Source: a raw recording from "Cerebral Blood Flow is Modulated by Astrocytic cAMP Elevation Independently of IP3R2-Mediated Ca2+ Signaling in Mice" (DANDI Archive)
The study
The authors ask whether a rise in astrocyte cAMP changes blood vessel diameter in mouse cortex, and whether that needs calcium release through IP3R2. bPAC, a bacterial enzyme that makes cAMP under blue light, is expressed in astrocytes by AAV.

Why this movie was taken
It is one of many recordings, from the control group compared with bPAC mice; what the controls express besides the indicator is not stated. Female C57BL/6j mouse, 11 weeks, ketamine-xylazine anaesthesia; somatosensory cortex seen from above by one-photon macroscope (560 nm excitation). Left: fluorescence of Pink Flamindo in astrocytes, brighter when cAMP rises; vessels are dark and single cells are not resolved. Right: smoothed change from the first 18 s, mid-grey for none, black -12%, white +12%. Blue light at 18.9-19.9 s; the even flash then is light leaking into the camera. The clip is an excerpt (raw frames 231-830 of 1600), 0-119.2 s, 150 frames about 0.8 s apart, each averaging 4 raw frames. Blood volume, movement and bleaching also change brightness; motion and bleaching are uncorrected. Contrast is fixed (gamma 0.7), orientation may be altered, spatial scale not recorded.

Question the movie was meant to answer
In a control mouse, does the fluorescence or the appearance of the vessels change after a blue-light pulse, and if so when and where?

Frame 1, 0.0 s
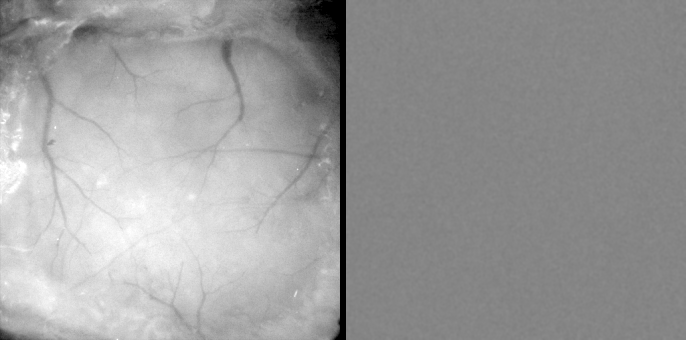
Astrocytes tile the cortex beneath these surface vessels and wrap the vessels that dive into it with their endfeet, so they sit between neurons and blood supply. In other work, noradrenaline and adenosine acting on Gs-coupled receptors drive their adenylyl cyclases to make cAMP, which activates PKA until phosphodiesterases break it down. Arterial smooth muscle sets vessel diameter, and whether astrocyte cAMP can influence it is the study's question.

Pink Flamindo reports cAMP here as a pooled signal from many astrocytes. Branching pial vessels stand out dark, mainly because haemoglobin absorbs the excitation and emitted light and blood carries no indicator; this view alone does not securely separate arteries from veins. The same absorption means that dilation or added blood volume could dim the signal without any fall in cAMP.

In bPAC mice, blue light would make cAMP directly inside astrocytes. This control tests what light, haemodynamics and bleaching do without that intended drive.

The cortex is now at rest before the pulse: the vessel tree is continuous, and the change map is nearly uniform, with no local departure in cAMP signal or blood volume. Ketamine-xylazine probably keeps noradrenergic drive low, since xylazine suppresses noradrenaline release.

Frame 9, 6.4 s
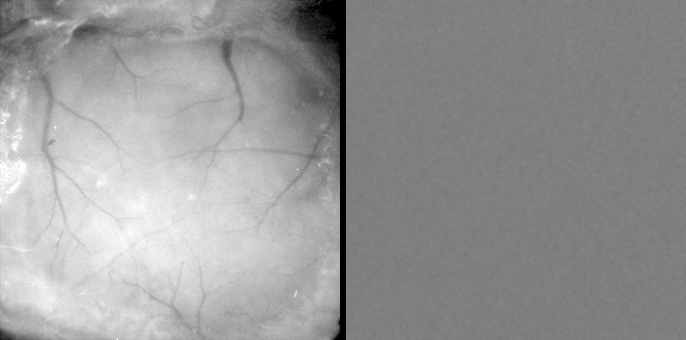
Astrocyte cAMP and cortical blood volume stay close to steady over these six seconds of rest. The pial vessels keep their course and apparent width, and no patch of cortex separates from its surroundings in the change map. The vessels are not perfectly still, however: near 5 s the trunks and smaller branches together brighten by 0.1-0.2% relative to the cortex beside them, too little to see by eye. The pooled Pink Flamindo signal slips by about 0.6%, almost evenly across the field.

A dilating artery should darken along its own branches, and locally released noradrenaline or adenosine would probably raise cAMP in patches. A slow, even decline instead fits gradual bleaching of the indicator under continuous excitation. A cortex-wide rise in blood volume or a slight fall in cAMP under anaesthesia could look the same. Because this drift precedes the blue light, a similarly slow, even dimming afterwards could not be credited to the pulse.

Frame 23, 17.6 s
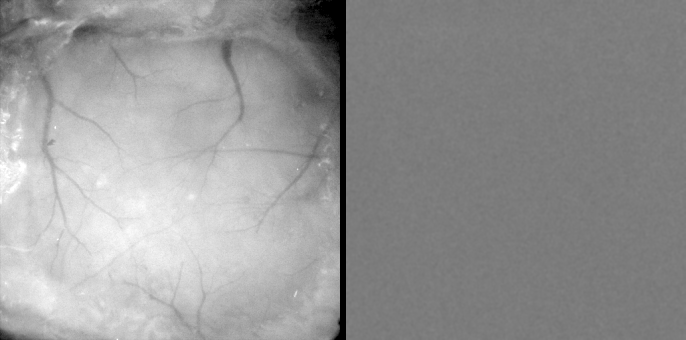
The resting cortex reaches the last moment before the pulse with no local change in astrocyte cAMP, but its vessels already fluctuate slightly. In other work arteries often show vasomotion at about 0.1 Hz as their smooth muscle contracts and relaxes (PMC11023696). Here the trunks and finer branches darken together by 0.1-0.2% relative to cortex near 10 s and brighten again by 17 s, about one cycle. No branch visibly widens or narrows. Tissue at the window margin near the upper trunk brightens and dims in step with it, so a tiny change in focus or brain height could produce this as readily as smooth muscle does.

The pooled Pink Flamindo signal falls by another 0.3%, evenly and mostly in the first half of the interval. Tissue at the window margins has dimmed much as the cortex has, which suits bleaching or a drift in illumination better than falling astrocyte cAMP. With the tissue this quiet, a localized or rapid change after the blue light should stand out, once the camera leak has ended; a vessel change of 0.1-0.2% would not.

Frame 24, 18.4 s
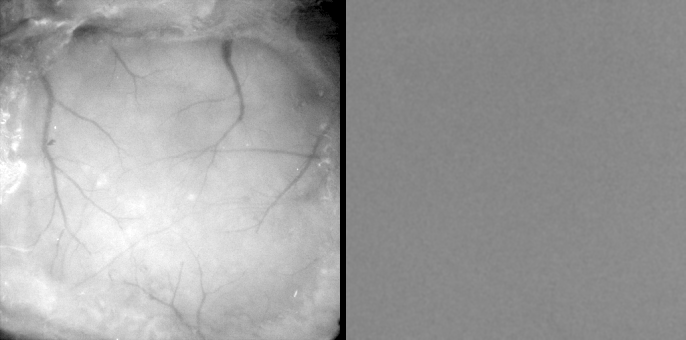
Neither the astrocytes nor the vessels show a convincing response here. The pooled signal steps up by roughly 1% across the whole field within one frame, reversing the slow decline seen before it, but the rise follows no vessel branch or patch of cortex. It is only marginally stronger toward one side.

The label falls half a second before the pulse, yet each frame pools about 0.8 s, so this one may already include the first blue light. Leak into the camera is therefore the likeliest cause.

A real cAMP rise would need adenylyl cyclase to make the messenger and Pink Flamindo to bind it, which usually takes seconds, and it should vary with astrocyte expression. Less blood volume could also brighten the cortex, but arterial constriction should be clearest along the branches, and these keep their width and course. The step therefore gives no evidence of raised cAMP; any response must be judged after the light ends.

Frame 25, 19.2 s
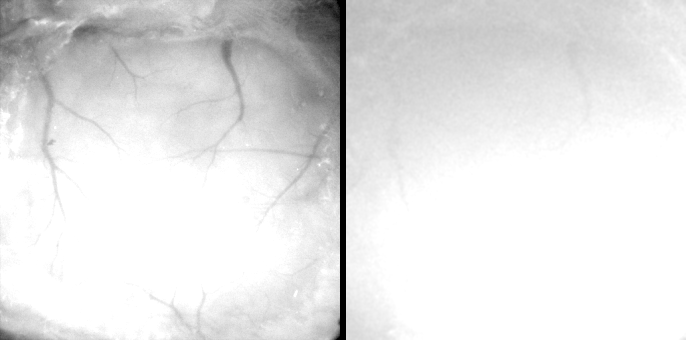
Blue light is now reaching the cortex, and the brightening cannot be read as an astrocyte cAMP response. The signal rises past the top of the change scale within one 0.8 s frame, as broad illumination graded across the cortex rather than following vessel territories, which supports leak as the cause of the smaller step before it. Branches in the brightest area disappear because the signal saturates there, not because arteries constrict; outside it the pial vessels keep their course and apparent width.

The larger trunks brighten slightly less than the cortex beside them. Haemoglobin absorbs blue light even more strongly than the imaging light, so blood probably removes part of the added light. Dilation could also darken trunks, but no widening is visible.

In other work, strong blue light alone relaxed arterial smooth muscle and dilated vessels in mice without introduced opsins. Whether that happens here must be judged after the light ends.

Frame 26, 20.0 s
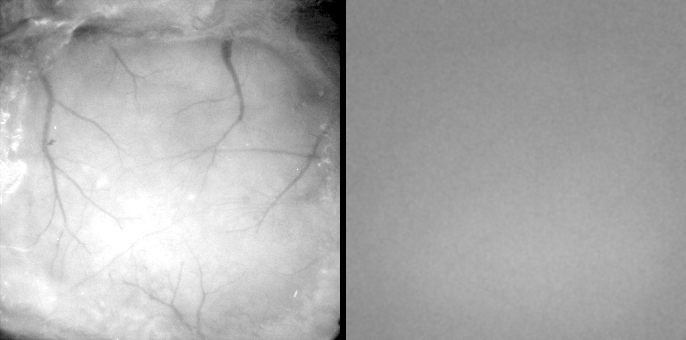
The blue light has just ended, and astrocyte cAMP shows no separable rise. Most of the added brightness is gone within one frame, far faster than phosphodiesterases would be expected to clear a real cAMP rise. About 3% remains, strongest where the flash was strongest and grading away smoothly without following vessel territories. This frame probably still includes the tail of the pulse, so leftover leak explains it most simply.

Pink Flamindo itself could also contribute: it is built on mApple, and in other work blue light transiently brightened another mApple-based indicator without any ligand, with a half-life of about 0.6-0.9 s (PMC3586699). Leak should vanish in the next frame, whereas such photoactivation would fade over a second or two and a cAMP signal would probably build or persist.

The branches hidden by saturation return with their earlier course and apparent width, and none stands out in the change map. The arteries have therefore not visibly constricted or dilated, although light-induced relaxation of their smooth muscle could take longer to appear.

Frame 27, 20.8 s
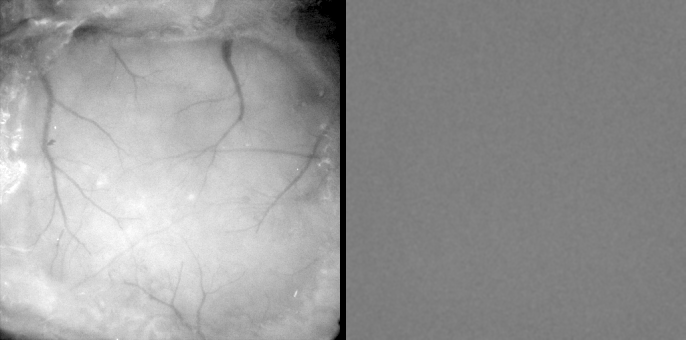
With the blue light off, astrocyte cAMP and cortical blood volume look almost as they did at rest. Nearly all the remaining brightness is lost within one 0.8 s frame, which fits the last of the leaked light. The return is not quite complete: the field stays about 0.2-0.3% brighter than just before the pulse, most where the flash was strongest. Because the light has ended, this small trace may be brief photoactivation of Pink Flamindo, as in other indicators built on mApple, or slow light emission from tissue or optics. It does not follow vessel territories.

Any cAMP made during the pulse should still be present, because phosphodiesterases usually take many seconds to clear it. In a bPAC mouse from the same study the signal is about 17% above rest at this same moment, so a response of that kind is absent here; a very small or delayed one is not ruled out.

The pial branches keep their course and apparent width, and none separates from the cortex beside it. About a second after the light is early for smooth muscle to have relaxed much, so slow dilation remains possible.

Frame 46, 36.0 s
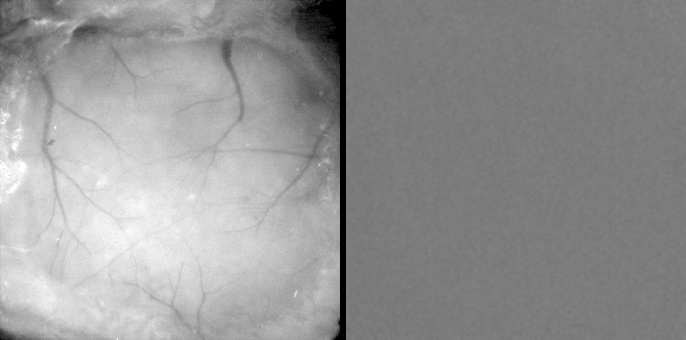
Neither the astrocytes nor the pial vessels show a delayed response during the first 16 seconds after the light. The pooled Pink Flamindo signal loses about 0.4% in the first four seconds and then stays level to within 0.1-0.2%. No patch brightens, as it probably would if cAMP had accumulated faster than phosphodiesterases removed it.

The pial branches keep their course, and the two largest trunks stay on average within about 1% of their resting width; relative to cortex they change by no more than about 0.1%. In other work light-induced arterial relaxation produced pronounced dilation in naive mice under ketamine-xylazine (PMC5290324), so a dilation of several percent in these trunks should have shown; a smaller one, or one in finer arteries, could remain hidden.

The first second of the decline carries the shape of the flash, so a fading trace left by the light probably contributes, perhaps from the indicator itself. The rest is as even as the drift before the pulse. Steady bleaching alone would not level off so soon, so slight changes in blood volume, cAMP or illumination may be adding to it.

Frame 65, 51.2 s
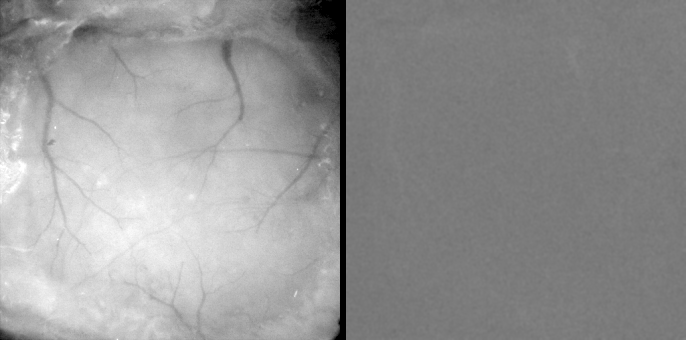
The pial vessels show the first vessel-linked change that can be seen by eye, about 31 s after the light, while astrocyte cAMP shows no local rise. The cortex is almost level, dimming by less than 0.1%. The trunks have been growing slowly brighter than the cortex beside them, and at 50-52 s they rise further, by about 0.4% in the upper trunk and 0.2-0.3% in the other vessels, together. Fluctuations half this size were already present before the pulse, so this is a stronger version of ongoing behaviour.

Less haemoglobin in the light path would brighten a vessel this way, through slight constriction, reduced filling or, in veins, a change in oxygenation. Neither large trunk narrows. Tissue at the window margin near the upper trunk brightens at the same moment, by about 0.3%, and a spot where two vessels meet at the opposite margin has become about 0.3% darker. That favours a small shift in focus or brain height; the vessels have not moved sideways measurably.

The direction is opposite to light-induced dilation, and the delay makes a direct effect of the pulse doubtful.

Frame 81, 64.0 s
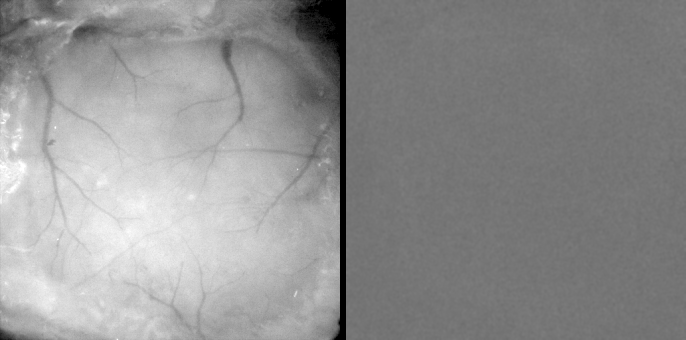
The pial vessels do not sustain the change seen at 51.2 s, and astrocyte cAMP still shows no local rise 44 s after the light. The upper trunk's brightening peaks near 52 s, falls to about 0.1% by 57 s, returns to nearly 0.3% at 58-60 s and fades again. The earlier event is therefore better read as a fluctuation than as the start of a vascular response.

The second rise follows the first by about 8 s, close to the period of vasomotion in other work, but the trunk does not change width with it. Tissue at the window margin near the upper trunk rises and falls with the trunk, so small shifts in focus or brain height explain it at least as well.

The cortex, nearly level until about 53 s, now dims again by about half a percent, almost evenly and in tissue at the window margins too. Bleaching or a drift in illumination is the simplest cause, although a pause followed by renewed dimming is not what steady bleaching alone would give. A cAMP rise should brighten Pink Flamindo, and arterial dilation should darken branches more than the cortex beside them.

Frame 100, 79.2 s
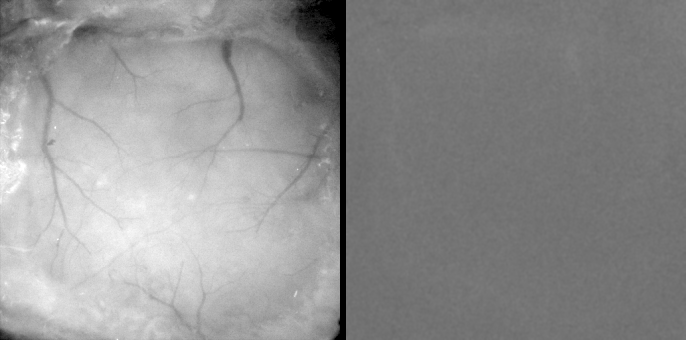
Astrocyte cAMP still shows no local rise 59 s after the light, and the pial vessels show two more brief, weak fluctuations. The upper trunk brightens by about 0.4% relative to cortex near 70 s, returns almost to its starting level by 73-76 s, then brightens by the same amount at 79.2 s; the other large trunk and finer branches follow at about half that size. Neither trunk visibly narrows.

With the earlier peaks near 52 and 59 s, the spacing is roughly 8-11 s, like the fluctuation present before the pulse. Slow vasomotion, in which arterial smooth muscle rhythmically contracts and relaxes, has such a period. But at 79.2 s tissue along the window margin brightens by about half a percent as well, away from the trunks, and it has risen with the upper trunk before. That favours a small shared shift in focus or brain height over constriction alone.

The cortex otherwise dims by less than 0.2%, so there is no sustained delayed response, and bleaching adds little here.

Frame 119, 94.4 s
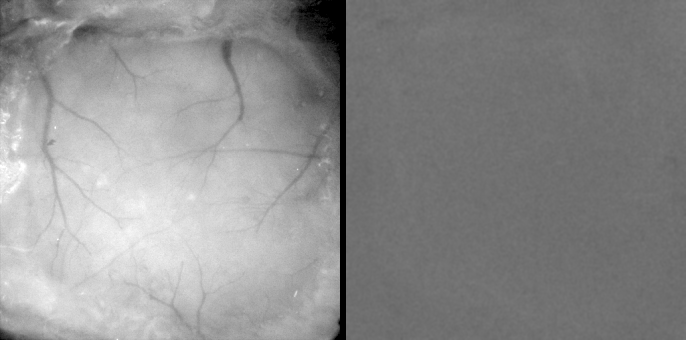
Astrocyte cAMP shows no local rise about 74 s after the light, but the whole cortex dims by about 0.4-0.5% within two seconds, between 80.8 and 82.4 s, and then stays near that level. The step covers every part of the field, and tissue at the window margins dims by nearly as much. Smooth bleaching would not produce so abrupt a step, and a fall in astrocyte cAMP would not be expected in the margins; a small change in illumination or brain height explains it more simply, although a rise in blood volume could contribute.

The pial vessels do not take part: the upper trunk stays 0.2-0.4% brighter relative to cortex, with weak swells near 88-90 s and again near the end, and it no longer falls back to its resting level. Its course stays the same and any narrowing is within about 2%, so arterial constriction is not established.

Tissue along the window margin near that trunk is less bright than at 79.2 s, and the spot where two vessels meet at the opposite margin remains darker than at rest. These contrast-rich edges are where slight focus or height changes would show most.

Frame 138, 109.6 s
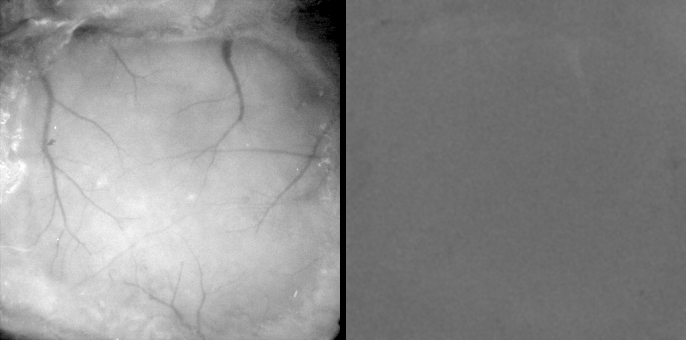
Astrocyte cAMP still shows no local rise about 90 s after the light, and the pial vessels show a weak change that now rests on a raised level. The upper trunk stays about 0.3% brighter relative to cortex through 99 s, about 0.4% at 100-108 s, and begins to rise further at 109.6 s, reaching 0.5%. Its course is unchanged and it is narrower by at most about 2-3%. The other vessels are also slightly raised, by 0.1-0.2%. A slow drift with fluctuations on top therefore fits better than rhythmic vasomotion alone.

Part of the drift may mean that vessels have dimmed less than the surrounding cortex, because light over them includes background that bleaches more slowly than Pink Flamindo. Fine bright specks in the tissue have lost about 2% of their contrast, much as the vessels have, so a slight loss of focus could add to it. Less haemoglobin in the lumen remains possible.

The dark spot where two vessels meet at the margin persists, and marginal tissue near the upper trunk stays brighter; since the vessels have not shifted sideways measurably, a change in focus or height is likelier than lateral movement. Elsewhere the cortex dims by about 0.3%, which fits bleaching.

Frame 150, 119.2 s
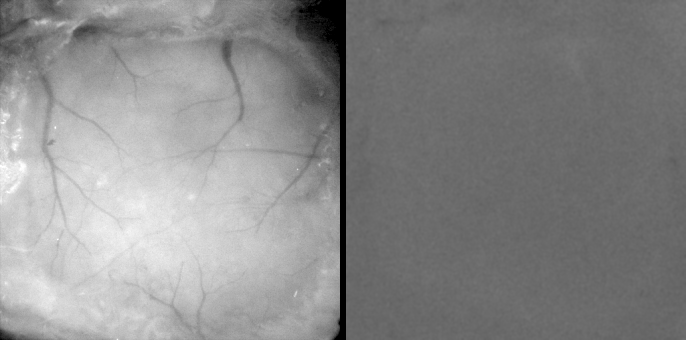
Astrocyte cAMP ends the clip with no local rise 99 s after the light, and the pial vessels show only further small fluctuations. The upper trunk reaches its strongest brightening of the clip, about 0.6% relative to cortex, at 110-111 s, with 0.2-0.3% in the other vessels, falls to 0.3% near 115 s and returns to about 0.6% at 117.6 s. Its course does not change, nor does its width by more than about 2%. Tissue at the window margin rises with it, so a small change in focus or brain height explains this at least as well as weak vasomotion.

The cortex is almost level here. Over the whole clip it has dimmed by about 2.5%, a little more at the centre of the window than toward several of its edges. This began before the pulse, paused after it and included a sharper step near 81 s, so bleaching is probably the main cause but not the only one.

In this control, then, the only clear light-locked event was the camera leak, followed by a trace of about 0.2-0.3% that faded within seconds. A bPAC mouse given the same pulse brightened by about 18% and took some 40 s to fall by half. Without intended bPAC drive, blue light produced no detectable cAMP rise or vessel response; small diameter changes, or slight cortex-wide shifts hidden within the dimming, cannot be excluded.

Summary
Astrocytes contact cortical vessels through their endfeet. They make cAMP with adenylyl cyclases and clear it with phosphodiesterases, while arterial smooth muscle sets vessel diameter. Pink Flamindo reports pooled astrocyte cAMP here, and blood darkens the vessels by absorbing light.

From 0 to 17.6 s the resting cortex dimmed by about 0.9%, evenly, with no local cAMP event; the vessels fluctuated together by 0.1-0.2% relative to cortex. The signal stepped up at 18.4 s, rose past the top of the scale at 19.2 s, fell to about 3% at 20.0 s and was within 0.3% of its earlier level at 20.8 s. This is camera leak: it followed the illumination rather than the vessels, and ended faster than cAMP should clear.

The cortex lost about 0.4% by 24 s, stayed nearly level to about 53 s, then dimmed again, with a step of 0.4-0.5% at 81-82 s. By 119.2 s it had dimmed by about 2.5% in all. From about 51 s the vessels' fluctuations became visible, at 0.3-0.6% in the upper trunk, on a slowly rising level and without clear narrowing.

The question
The movie answers this partly. Fluorescence changed clearly only around the flash (18.4-20.0 s), broadly across the field, and that was leak. A flash-shaped trace of 0.2-0.3% remained at 20.8 s and faded within seconds. From 20.8 to 36.0 s no patch of cortex showed a cAMP rise, and the two largest trunks stayed on average within about 1% of their resting width. In a bPAC mouse given the same pulse, the signal rose by about 18% and took some 40 s to fall by half, so a response of that kind would have been obvious. Three other anaesthetised control recordings likewise dimmed by about 2-3% without a sustained rise. The trunk brightenings near 51, 59, 70, 79, 111 and 118 s resemble a fluctuation present before the light, so they are not a convincing light response. Dilations of a few percent, responses in fine arteries or hidden by the leak, and slight cortex-wide shifts within the dimming remain possible. These few recordings cannot speak for the whole control group.

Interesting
1. The vessels brightened and dimmed together roughly every 8-12 s, before and after the pulse. Weak vasomotion has such a period, but trunk width did not follow, and tissue at the window margin near the upper trunk rose and fell with it. With no measurable sideways movement, a shared shift in focus or brain height is at least as likely; the slow rise beneath it, also present in other controls, could reflect slower-bleaching background or focus drift. The fluctuation is fairly secure, its cause is not. Focus-tracked diameter profiles, a two-wavelength haemoglobin measurement and a breathing record would separate these.

2. A trace graded like the flash outlasted the light, here and in other controls given 1 s pulses. Photoactivation of Pink Flamindo could explain it: another mApple-based indicator shows this with a half-life of about 0.6-0.9 s (PMC3586699). Slow emission from tissue or optics is not excluded. The trace is moderately secure; its cause is a guess. A cAMP-insensitive Pink Flamindo mutant, varied blue-light doses and mice without indicator would test this.

3. No patch of astrocytes showed a spontaneous cAMP rise in two minutes. Anaesthesia may have kept noradrenergic drive low, though pooling could hide single-cell events. The absence is fairly secure at this scale; the explanation is a guess. Awake imaging, two-photon imaging and a noradrenaline challenge, which would also confirm indicator sensitivity in this mouse, could test it.

